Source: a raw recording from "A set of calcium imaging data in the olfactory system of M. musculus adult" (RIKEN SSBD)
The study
The authors use in vivo two-photon GCaMP imaging in adult mice to record sensory neuron cell bodies, their axon terminals in olfactory bulb glomeruli, and mitral/tufted cell dendrites and cell bodies, comparing activity during nasal airflow and during odors.

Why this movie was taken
It is one trial (field anterior3, trial 4) of a series repeating nasal airflow at different rates (50, 100, 200, 300 in the listed files). Here the rate is 100, probably mL/min. GCaMP (variant not recorded) reports calcium in mitral/tufted cell dendrites in glomeruli. Both panels show the same 509 x 509 µm field, 1.99 µm per pixel. Left: fluorescence in gray, fixed contrast, lightly smoothed. Right: dF/F against the mean of 0-9 s, 4 µm blur: black no change, red +30%, yellow +80%, white +150% or more, blue -25%, cyan -50%. 104 frames, 0.429 s apart, 3-frame running mean, 0.0 to 44.2 s of a 45 s recording. Stimulus times are not recorded; airflow onset at about 13 s is only inferred from other sampled trials, and its end is unknown. No motion or bleaching correction; detector offset not subtracted. Single sniffs cannot be resolved, and fast flicker or banding may be aliasing. The recording was not chosen for its content and may be uneventful.

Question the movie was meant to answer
Does calcium in mitral/tufted cell dendrites change during nasal airflow at this rate, and if so where, when and in which direction?

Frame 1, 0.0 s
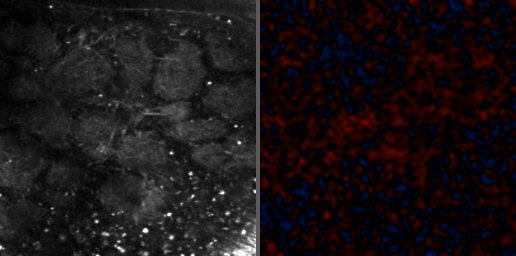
This is the input layer of the olfactory bulb, where mitral and tufted cells spread the tufts of their apical dendrites inside glomeruli. Each rounded patch of GCaMP-filled neuropil, about 100 µm across, is one glomerulus. The dark seams between patches are probably periglomerular cells and other tissue lacking the sensor, and the fine bright fibres are probably dendrites running between or into the tufts.

From other work, sensory neurons expressing the same receptor converge on one glomerulus and release glutamate onto these tufts, while local interneurons inhibit both the terminals and the dendrites. Calcium enters the dendrites through glutamate receptors and voltage-gated channels, so GCaMP reports the balance of excitation and inhibition. Many olfactory sensory neurons also respond to mechanical pressure, so airflow without odor could drive some glomeruli and, through lateral inhibition, quiet others.

The tufts are now at rest, before the inferred airflow. Calcium is only slightly above the 0–9 s mean in some central glomeruli, in weak patches that mostly ignore glomerular borders. This may be ongoing breathing-related activity, early bleaching or noise. No glomerulus stands out as active. The dense bright specks at one corner of the field show no matching calcium change and may be autofluorescent or sensor-filled deposits.

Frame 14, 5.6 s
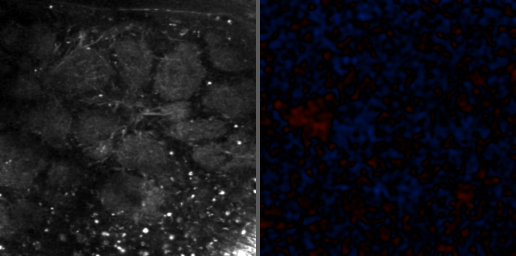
The mitral and tufted cell tufts of one glomerulus, toward the left side of the field, are now taking up calcium on their own, well before the inferred airflow. Their GCaMP signal was 3-4% below the baseline mean around 4 s, was patchily raised by 4.7 s, and is now about 5% above it, a rise of roughly 10% that stands only a few times above the noise. It largely fills this glomerulus and its edge shows more clearly against its neighbours, which favours shared tuft activity over noise. Ongoing sensory input from breathing, or a spontaneous burst synchronised within the glomerulus, could produce it.

A rise of similar size, about 5-7%, came at 1.7-2.1 s in glomeruli on the opposite side and had faded by 4.3 s. Its band-like remnant at 2.6 s may partly be aliasing.

Most other tufts have slipped about 1% below the mean. Because the drop is diffuse and ignores glomerular borders, breathing-related fluctuation, bleaching or slight focus drift explains it better than lateral inhibition from the active glomerulus. Resting activity is therefore not flat, but its transients are small, and any airflow response must exceed them.

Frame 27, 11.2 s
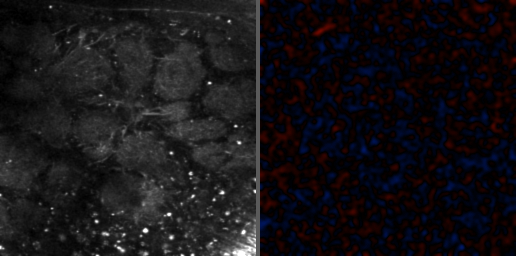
The active glomerulus has gone quiet: calcium in its mitral and tufted cell tufts was back near baseline by 6.4 s, less than a second after the peak, and has not risen again. So fast a return points to a brief burst, with calcium then pumped out of the dendrites, rather than sustained drive. No other glomerulus has taken over, and the remaining weak ups and downs cross glomerular borders and change from frame to frame. The earlier diffuse dip has not deepened steadily, so bleaching explains it less well than fluctuation or noise.

One short, fibre-shaped rise appears by 10.3 s and persists now among the dendrite-like processes above the upper-left glomerulus. It could be calcium in a single dendrite, but the fibres there also look different from before, so a slight focus or position shift is more likely. A small dip in the fibre-rich central tissue at 9.4–10.3 s has faded and may share that cause.

The tufts are therefore close to rest before the inferred airflow.

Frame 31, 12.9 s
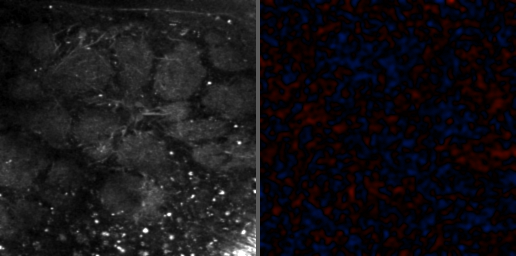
Two glomeruli fire briefly and then quieten. Calcium rises in the mitral and tufted cell tufts of a left-side glomerulus, the one that burst at 5.6 s, from about 4% above baseline at 11.6 s to about 8% at 12.4 s. Tufts near the opposite edge, where calcium also rose around 2 s, climb from 12.0 s and reach about 6-10% at 12.4 s. By 12.9 s both have fallen to about 3-5%. The near-coincidence suggests a common drive, probably a breath or a small change in nasal airflow, but chance overlap of spontaneous bursts is possible.

The start precedes the inferred airflow by about a second, more than the frame averaging alone explains. Five other trials of this field show no such rise in either glomerulus at this time, so the pair of bursts is more likely resting activity than an early airflow response.

The faint dip now over the upper central glomeruli is only 1-2% and crosses their borders, so it is weak evidence for inhibition. The fibre-shaped rise is weaker from 11.6 s, consistent with a passing shift.

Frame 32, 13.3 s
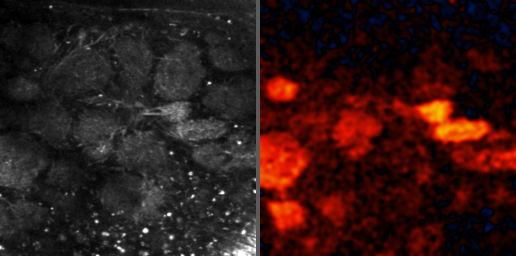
Mitral and tufted cell tufts in many glomeruli now take up calcium almost together, a far stronger and wider event than the resting bursts. Two adjoining glomeruli right of centre are strongest at roughly 50-65% above baseline, and dendrite-like fibres entering one of them brighten too. Three left-side glomeruli reach about 33-37%, and others, including the right-edge tufts active at 12.4 s, rise by about 20% or less. The rise fills whole glomeruli without shifting them, so movement is unlikely.

The timing fits the inferred airflow onset, and the same abrupt rise comes at this time in five other trials of this field, so airflow is the probable trigger and mechanosensory input from receptor neurons the probable drive, though residual odor carried in the air could also contribute. Because each frame averages three, the true rise is steeper.

The large upper glomeruli barely change, at 2-7%, but this does not yet show selective drive: the image is built line by line, and the rise fades smoothly toward the upper lines, as if those were scanned before the onset. A clearer sign of unequal drive is a glomerulus near the right edge that gains only about 3%, although it is scanned almost together with the strong pair. The faint dip above the upper glomeruli ignores borders and does not establish inhibition. Weak signal between active glomeruli may be out-of-focus light or diffuse neuropil activity.

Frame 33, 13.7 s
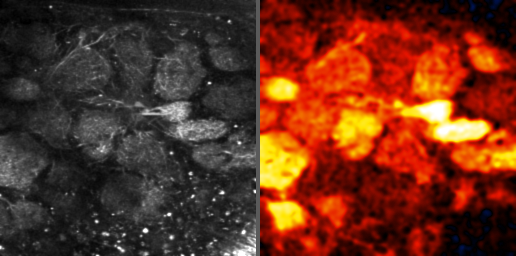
The airflow-timed response now recruits most of the glomeruli and deepens where it began. In the two strongest glomeruli, mitral and tufted cell tufts reach about 130-150% above baseline or more. The strong left-side glomeruli more than double their rise, to about 80-95%. Calcium also climbs along dendrite-like fibres leading into one of the strong pair and along those beside the upper-left glomerulus, so processes outside the tufts probably share the excitation.

The large upper glomeruli have now joined at about 40%, and the narrow one between them at 25%. Their apparent lateness is best explained by line-by-line scanning, which sampled them before onset in the previous frame: the delay grows smoothly toward the first-scanned lines, whichever glomerulus lies there, and recurs in other trials. The order of recruitment therefore cannot be read at this frame rate, and a weaker or slower input to these glomeruli is not needed. Selectivity survives as graded strength: a glomerulus near the right edge reaches only about 20% and some lower ones 13-15%, beside strongly active neighbours.

The faint upper dip has turned into a rise, which further weakens the case for inhibition there. The raised signal between glomeruli may be diffuse neuropil or out-of-focus light.

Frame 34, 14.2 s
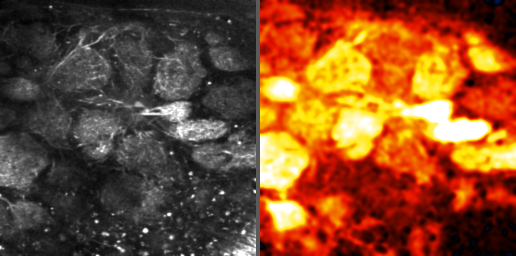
Calcium is still climbing in the mitral and tufted cell tufts of nearly every responding glomerulus, so excitation still outpaces calcium clearance. The leading pair now exceeds 150% throughout, beyond what the display can rank. The strong left-side glomeruli reach roughly 120-150%, and the large upper ones about 75-85%, with calcium unevenly distributed across their tufts; the narrow glomerulus between those is lower, near 50%. The glomerulus near the right edge climbs to about 37%, so it is weak rather than silent.

The similar steps over three frames are what three-frame averaging would make of an abrupt onset. The real rise may therefore be faster than it looks, and the steady climb is not evidence of slow recruitment.

The ranking of strong and weak glomeruli is largely preserved, favouring input of different strengths, probably mechanosensory, over a uniform network surge. Lower regions remain weakest, and no glomerulus falls below baseline. Inhibition may still limit the weak responders, but it produces no visible suppression here.

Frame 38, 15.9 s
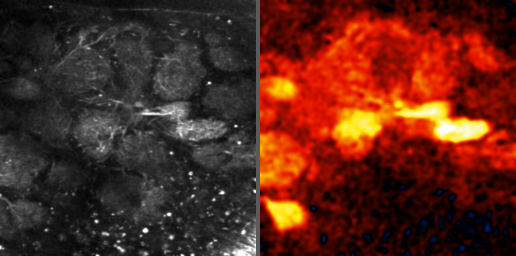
The response peaks at about 14.6 s and then recedes, as calcium clearance overtakes entry in the mitral and tufted cell tufts. A small glomerulus in the lower field turns down first, from 14.2 s, and is near 10% now. The large upper-left glomerulus climbs to about 115% and its right-hand counterpart to about 90%, and both fall to roughly 30-35%, while the leading pair still holds about 100-125%, along with the fibres entering it.

The decay differs between glomeruli: the lower-left one and the large one at the left edge were similarly strong at 14.2 s, yet the first keeps almost 90% and the second about 45-50%. Uniform clearance of calcium from similar peaks would hardly separate them so far, so drive probably persists longer in some glomeruli, or inhibition cuts it shorter in others. In other work, adapting and sustained glomerular responses already differ in the glutamate arriving on the tufts, with matching calcium [PMC8059884].

Receptor neuron adaptation, presynaptic inhibition of their terminals, or the end of a single strong sniff could all explain the decline. Whether airflow continues cannot be told from this fall alone. The specks below baseline in the lower field fit no glomerulus and are probably noise, so suppression remains unshown.

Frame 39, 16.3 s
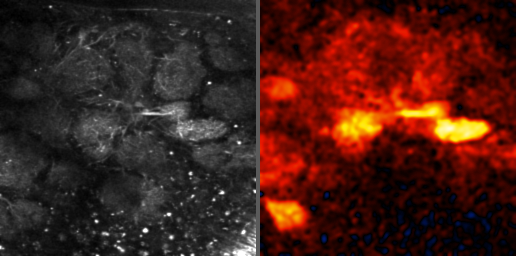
The mitral and tufted cell tufts keep losing calcium at different rates, leaving the response increasingly confined to a few glomeruli. The small glomerulus near the left edge falls from about 70% to 40% above baseline. The left-central one, only slightly higher at 15.9 s, still holds about 70-80% in its core. The lower-left glomerulus drops to roughly 60%, and the large upper ones to about 20-25%. The leading pair is already separating: its outer glomerulus holds about 100% and the entering fibres about 90%, while its partner averages about 65%, with only its brightest part near 95%.

This divergence again argues against uniform calcium clearance, and fits input that persists longer, or inhibition that is weaker, in some glomeruli. Different sensor levels or calcium buffering could also contribute. Within the left-central glomerulus, the core stays well above the lower rim, so its dendrites are probably unequally driven, though overlapping neuropil could produce the same pattern.

The scattered specks below baseline in the lower field still match no glomerulus, so they do not show inhibition.

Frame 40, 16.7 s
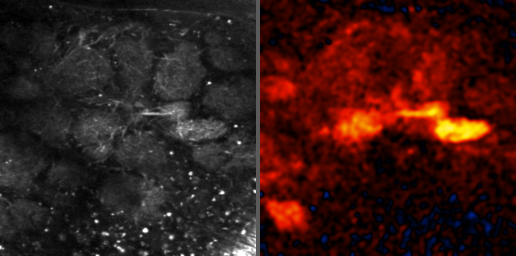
Most responding tufts now appear to be clearing calcium with little fresh input. The left-central glomerulus falls from about 80% to 55% above baseline in its core, the lower-left from 60% to about 36%, and the left-edge one from 40% to about 26%. Each loses roughly a third, so this step alone fits common clearance of calcium and decay of GCaMP, and it gives less support to the divergent drive I inferred at 16.3 s.

The leading pair stays apart but falls in parallel. The outer glomerulus still holds about 75-95% and its partner about 55%, each having lost only about a fifth, while the thin fibres lose over a third and reach about 55%. Input probably lasts longer in the pair than in the left-side glomeruli, although slower calcium clearance is possible.

Within the left-central glomerulus, the same subregions stay highest as it dims. The pattern also recurs in five other trials and does not follow resting brightness, so it is a stable property of this tissue rather than noise, probably different dendrites or overlapping neuropil. The lower specks below baseline are slightly more numerous but outline no glomerulus, so inhibition is still not shown.

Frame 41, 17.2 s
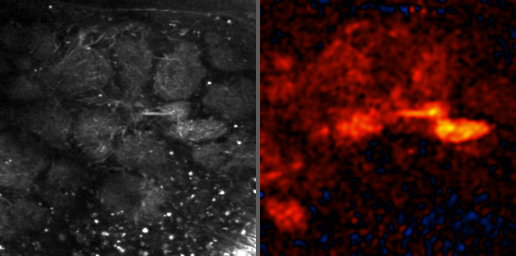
Calcium clearance continues in the mitral and tufted cell tufts, with no sign of a second burst of drive. The left-central glomerulus falls from about 55% to 40% above baseline in its core, and the lower-left one from about 36% to 24%. The left-edge glomerulus loses over a third of its rise, reaching about 16%, and is barely distinct from its surroundings. The outer glomerulus of the leading pair still holds roughly 50-70%, and its partner and entering fibres about 45%, brighter in places.

The outer glomerulus remains highest but is no longer the slowest to fall: it loses about 30%, much like the left-side glomeruli, while its partner and fibres lose about a fifth. Its brightness therefore reflects its higher start as much as lingering input. The large upper glomeruli fade little, leaving a weak, diffuse rise near 15%.

New specks below baseline appear beside the left-central glomerulus, partly over its lower neighbour, and others multiply in the lower field. Local inhibition could begin this way, but they are scattered and fill no glomerulus, so noise around a falling signal remains likelier.

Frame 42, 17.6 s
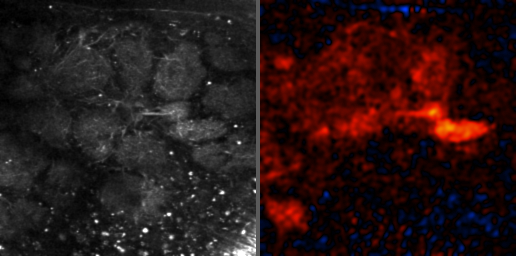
Calcium is leaving the mitral and tufted cell tufts unevenly again. The left-central glomerulus loses about 40% of its rise, from 40% to 25% above baseline in its core, while the lower-left one slips only from about 24% to 20% and now slightly exceeds it on average. A small patch at the left-central glomerulus's outer edge also barely fades. This weakens the common clearance I favoured at 16.7 s and suggests that input, inhibition or calcium buffering differs between glomeruli, though one step near the noise is limited evidence.

In the leading pair, the outer glomerulus falls to about 40-50%, its partner to roughly 30%, with a core near 50%, and the entering fibres lose about half, to 23-29%. Clearance may be faster in these thin processes, whose large surface favours calcium extrusion.

Specks below baseline persist and slightly enlarge in the glomerulus below the left-central one. Inhibition is possible, but averaging carries noise between frames, and similar specks appear outside the upper-left glomeruli.

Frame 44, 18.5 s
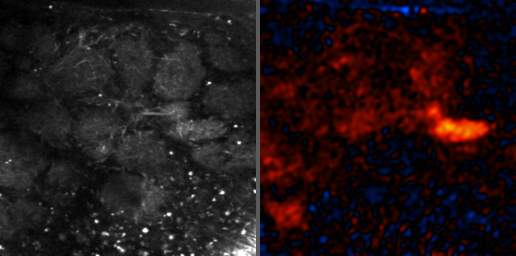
The outer glomerulus of the leading pair stops losing calcium and begins to regain it while its neighbours keep falling. Its mitral and tufted cell tufts level at about 40% above baseline around 17.6-18.0 s and are now near 45%, ending the steady decline since about 15 s. Clearance alone can only lower the signal, so continuing or renewed excitation is the likelier explanation, perhaps a sustained airflow input or another breath. The same levelling near 40% occurs in two other trials at this flow rate, which favours airflow.

Its partner averages about 20%, with a core near 40%, and the fibres entering that partner drop to about 13-17%. The drive is therefore probably not shared equally by the pair, and the early fading of the fibres still fits faster extrusion from thin processes. The left-central and lower-left glomeruli are at about 11% and 17%, and the large upper ones also dim.

Below-baseline specks are joining across much of the glomerulus beneath the left-central one, and a patch appears in a lower central glomerulus. Averaged over either glomerulus the dip is only 1-2%, no larger than resting fluctuations, so it does not establish suppression; similar dips at the field's upper edge and upper right also allow bleaching or focus drift.

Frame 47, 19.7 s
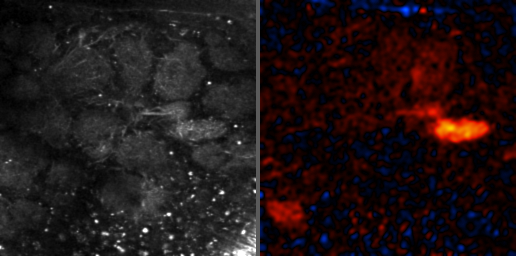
The airflow-timed response has narrowed to one strongly active glomerulus and one weaker one. The outer glomerulus of the former leading pair has held at roughly 40-50% above baseline for about two seconds, well below its own peak, so a saturated sensor cannot explain the plateau. It also rose slightly, to about 50% at 18.9 s. Ongoing excitation of its mitral and tufted cell tufts, perhaps from receptor neurons that adapt slowly to airflow, is the best reading, although repeated breaths blurred together would look the same. Other trials of this field tie the plateau to airflow: it returns at a similar height in two trials at this rate, is absent at half the rate and is about twice as high at double the rate.

The lower-left glomerulus also holds near 17%, suggesting weaker sustained drive. Meanwhile the left-central and left-edge tufts fade almost to baseline, and the partner glomerulus drops to about 18%, little above its entering fibres, as calcium clearance finishes there. The large upper right glomerulus keeps a faint, diffuse rise near 8%.

The below-baseline patch in the lower central glomerulus has broken up, weakening the case for suppression there. Specks beneath the left-central glomerulus persist and spread leftward across borders, so drift or bleaching remains as plausible as inhibition.

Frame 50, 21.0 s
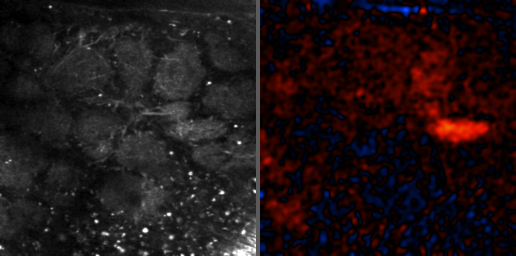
The longest-lasting response is waning too, so excitation of the outer glomerulus of the former leading pair is weaker for now. Calcium in its mitral and tufted cell tufts slips from about 48% to 32% above baseline. This decline is slower than the initial fall of most glomeruli, which fits slowly adapting input, inhibition building up or a pause between breaths, rather than drive stopping abruptly. The lower-left glomerulus holds near 17% until 20.6 s, then drops to about 10%. Its dip and that of the outer glomerulus come together, so a shared change in airflow or breathing is likely.

The fibres entering the partner glomerulus are down to about 6%, while a small core of its tufts keeps about 20%. The large upper right glomerulus instead strengthens slightly, to about 10%, and 15-18% in places, so weak renewed excitation is possible.

The below-baseline patch in the lower central region returns more broadly but averages only about 2%. A deeper dip, about 5%, forms along the fibre-rich seam at the lower rim of the left-central glomerulus, where a similar dip came before the airflow. Inhibition, bleaching and focus drift remain unresolved.

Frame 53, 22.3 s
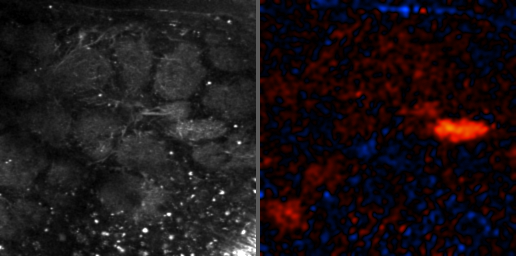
The outer glomerulus of the former leading pair is no longer losing calcium and brightens slightly, from about 32% to 38% above baseline. The lower-left glomerulus recovers in step, from about 10% to 14%, and a glomerulus between it and the left-central one rises weakly from 21.9 s, to about 7%. Mitral and tufted cell tufts in these glomeruli are probably still being excited in a waxing and waning way, perhaps by breaths blurred together or by fluctuating airflow input, although the changes are small.

The large upper right glomerulus does the opposite, falling from about 10% to 3% by 22.3 s, so its strengthening was brief and the drive is not shared by all tufts. The partner's core keeps a weak signal, with a faint extension along its entering fibres.

The dip along the lower rim of the left-central glomerulus deepens to about 6-8%, and a faint one appears toward the upper right. The rim dip recurs at this stage in trials at this rate and at half of it, so it may be a real stimulus-linked decrease, but it is shallow, covers only part of the glomerulus and lies where fine structure is sensitive to movement. Suppression is therefore suggested rather than proven.

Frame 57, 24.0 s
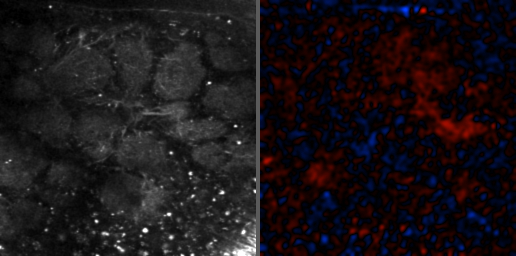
The sustained response collapses: the outer glomerulus of the former leading pair loses its drive, and its mitral and tufted cell tufts clear calcium quickly. Its signal holds at about 35-38% above baseline until 22.7-23.2 s, then falls through roughly 23% at 23.6 s to 12% now, with a time constant near 0.8 s. Clearance this fast rules out slow calcium removal as the cause of the long plateau, so continuing excitation must have maintained it.

The lower-left glomerulus fades slightly earlier, nearing baseline by 23.6 s. An ending about 10 s after the inferred onset suggests that airflow stopped. Other trials of this field support this: with a plateau near 40% or near 90%, at three flow rates, the same glomerulus halves at this same moment, which adaptation or a missed breath would not do.

The large upper right glomerulus rises faintly and as a whole at 23.2-23.6 s, to about 6%, and is patchier now; separate weak excitation could explain this, but it is close to the noise. The glomerulus between the lower-left and left-central ones keeps a weak rise near 8%. The diffuse dips barely change, so they show no new inhibition accompanying the collapse.

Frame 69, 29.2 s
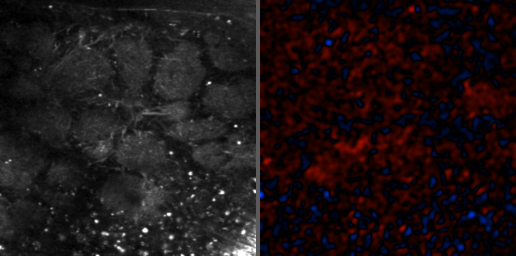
The airflow-timed response is over, and weaker, slower calcium rises follow in other glomeruli. The outer glomerulus of the former leading pair reaches baseline by 24.5-24.9 s and does not recover, so its sustained drive has ended.

Mitral and tufted cell tufts in a small lower-left glomerulus, already weakly active, instead rise to about 13% above baseline at 25.3-26.6 s, 15% or more in their core, then fade to about 8-10%. The narrow upper central glomerulus rises to about 8% around 27.5-28.3 s. Both also rise after the main response in most other trials of this field, and the lower-left one is flat before airflow in all, so these are probably after-effects of airflow, such as rebound from inhibition or delayed input, rather than spontaneous bursts. A right-edge glomerulus brightens briefly to about 10% at 28.3 s; other trials give no consistent match, so that one may be spontaneous or breathing-related.

The dip at the lower rim of the left-central glomerulus reverses, from about 6% below baseline to 9% above by 28.8-29.2 s, alongside a faint rise of about 2% across the field. Bleaching cannot reverse like this, so it explains the dip poorly. The widespread part ignores borders and suggests a focus or brightness fluctuation; the larger local swing could be release from inhibition, but shifting fine structure could produce it too.

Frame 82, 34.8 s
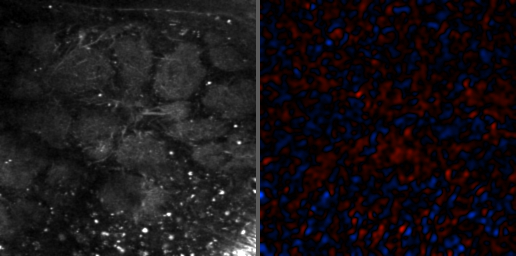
Activity keeps settling toward rest through weak, staggered rises in single glomeruli, with nothing like the airflow-timed response. Mitral and tufted cell tufts in the central glomerulus between the left-central one and the former leading pair gain calcium at about 30 s, to about 8-9% above baseline and 11-14% at their brightest. They fade to about 3% by 31.8 s, rise weakly again around 33 s and keep about 4% now. The rise follows that glomerulus while its left neighbours fall, so local drive fits better than focus drift. A rise peaking between 30 and 33 s also appears in this glomerulus in most other trials of this field, including one at a different flow rate with a similar size, so a delayed after-effect of the airflow is likelier than a chance burst.

A left-side glomerulus rises to about 4-7% at 31.8 s and the narrow upper central one to about 6% at 33.0 s, both briefly. Meanwhile the lower-left and right-edge rises dwindle, as calcium is cleared from their tufts.

The widespread rise seen at 29.2 s fades, and a dip of a few percent at most gathers over the left-side and left-central glomeruli from 33.0 s. It crosses their borders, so a slow brightness or focus fluctuation remains likelier than inhibition.

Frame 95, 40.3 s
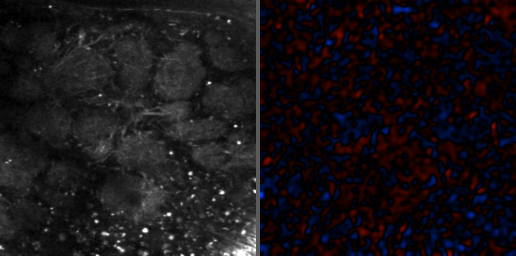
Weak calcium rises keep appearing in individual glomeruli, so the circuit is at its fluctuating rest rather than silent. Mitral and tufted cell tufts in the central glomerulus lose nearly all their calcium by 36.5 s, regain about 7% above baseline at 38.2-38.6 s, up to 11% locally, and are almost clear again now. This is slightly smaller than the rise at 30.0 s, and by now probably reflects intrinsic synchrony or breathing-related input; other trials show no comparable second rise at this time. The interval is far longer than a mouse breath, so not every breath drives it, unless slow sampling hides the rhythm.

Tufts in a small lower-left glomerulus rise to about 6-8% near 36 s and hold about 4-7% until 39 s, while the right-edge tufts rise to about 5-8% only around 37.8 s. These sizes are close to the resting transients seen before the airflow, and their staggering argues against a common airflow drive.

A faint dip of 1-3% touches the left-central glomerulus and the outer glomerulus of the former leading pair. Depression after strong activity is possible in the latter, but the dip is weak and patchy, so suppression remains unproven.

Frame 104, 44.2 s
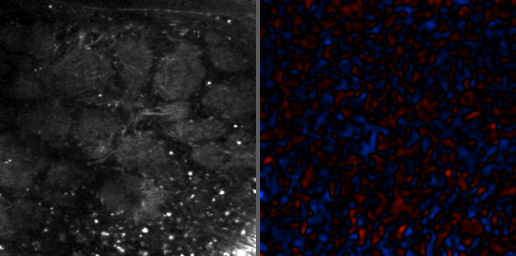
The circuit ends near rest, with two weak rises that resemble glomerular activity. Mitral and tufted cell tufts in the small lower-left glomerulus gain calcium at 41.6-42.5 s, to only about 3-6% above baseline, and are largely clear by 42.9 s. The partner glomerulus of the former leading pair then rises from about 2% below baseline to about 6% above at 42.5-43.3 s and falls back by 43.8 s, without its outer neighbour. The central glomerulus does not refill, so its two earlier rises establish no regular rhythm. The large upper-left glomeruli brighten faintly around 42 s, but too diffusely to show shared drive.

By 43.8-44.2 s a shallow dip spreads across the left and central tissue. It is deepest, about 9%, along the fibre-rich seam beside the left-central glomerulus and crosses glomerular borders, so a small focus or position shift explains it better than inhibition.

Overall, dendritic calcium rose strongly but unequally across glomeruli near the inferred airflow onset, decayed within seconds in most, and stayed high for about 10 s in one. That fits airflow-driven excitation of differing strength and adaptation. Repetition of this time course in other trials strengthens the link, though the stimulus time itself is unrecorded. Shallow local dips occurred, but suppression was not established.

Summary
Mitral and tufted cells receive receptor neuron input on dendritic tufts inside glomeruli, so GCaMP there reports excitation shaped by local inhibition. At rest the tufts were not silent, but transients were small: single glomeruli rose by about 5-8% near 2 s and 5.6 s, and two did so at 12.4 s. From 13.3 s, near the inferred airflow onset, calcium rose across most glomeruli. Two adjoining glomeruli were strongest and exceeded 150% above baseline by 14.2 s, while the large upper glomeruli reached about 90-115% and some lower ones stayed near 20-50%. The upper glomeruli seemed late only because the image is scanned line by line. The response peaked around 14.6 s. By 17.2 s most tufts had lost much of their calcium, at rates that differed between glomeruli. The outer glomerulus of the leading pair instead held a plateau of about 40-50% from 18 s, dipped, partly recovered at 22.3 s and fell with a time constant near 0.8 s to baseline by 24.9 s. So fast a fall means continuing excitation had kept it high. Weak rises of about 5-15% then followed in a few other glomeruli, and the tissue was near rest at 44.2 s.

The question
Yes, dendritic calcium clearly changed, and the direction was upward: it was near baseline at 0.0 s, widely raised at 13.7 s, largely fading by 17.2 s, confined mainly to one strong glomerulus at 22.3 s, and at rest by 44.2 s. The increase was widespread but unequal, strongest in the adjoining pair right of centre and in several left-side glomeruli. Two other trials at this rate repeat the onset, the plateau and the ending. Single trials at other rates give a similarly large first peak, but no plateau at half the rate, and plateaus about twice as high and in many more glomeruli at double and triple the rate. All trials with a plateau end it together near 23-24 s, so airflow probably lasted about 10 s. Suppression is not established here: dips were shallow and mostly crossed borders. One at the lower rim of the left-central glomerulus, about 5-8%, recurs in other trials, but a similar dip came before airflow. Stimulus times are unrecorded, and residual odor or altered breathing could contribute.

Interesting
1. Neighbouring glomeruli differ in persistence. The leading pair started together, but only the outer one kept a strong plateau to about 23 s, in all three trials examined at this rate. At higher flow its partner stayed high too, so the two may differ in threshold or adaptation of the sustained input. I am confident of the difference but unsure of the cause. In odor responses, sustained and adapting patterns already appear in the glutamate input to the tufts [PMC8059884], so imaging receptor terminals and tufts together across timed airflow steps would test this.

2. A few glomeruli rise only weakly during airflow and again after it ends. The small lower-left one reached about 13% at 25-27 s and the central one about 9% at 30 s. The first does so after the main response in all six trials examined and is flat before it; the second in most. This looks like a delayed after-effect, such as rebound from inhibition, more than spontaneous bursting. Confidence is moderate. Varying airflow duration, with respiration recorded, would show whether the rise is locked to offset. The small bursts before airflow do not repeat between trials and are probably resting activity.

3. The left-central glomerulus dimmed unevenly, with the same subregions staying highest. The pattern repeats across trials and does not follow resting brightness, so it is real structure rather than noise. Its dendrites may receive different input, or overlapping neuropil may differ. Confidence in the pattern is good, in the cause low. Sparse labelling and volumetric imaging would show whether individual tufts differ.

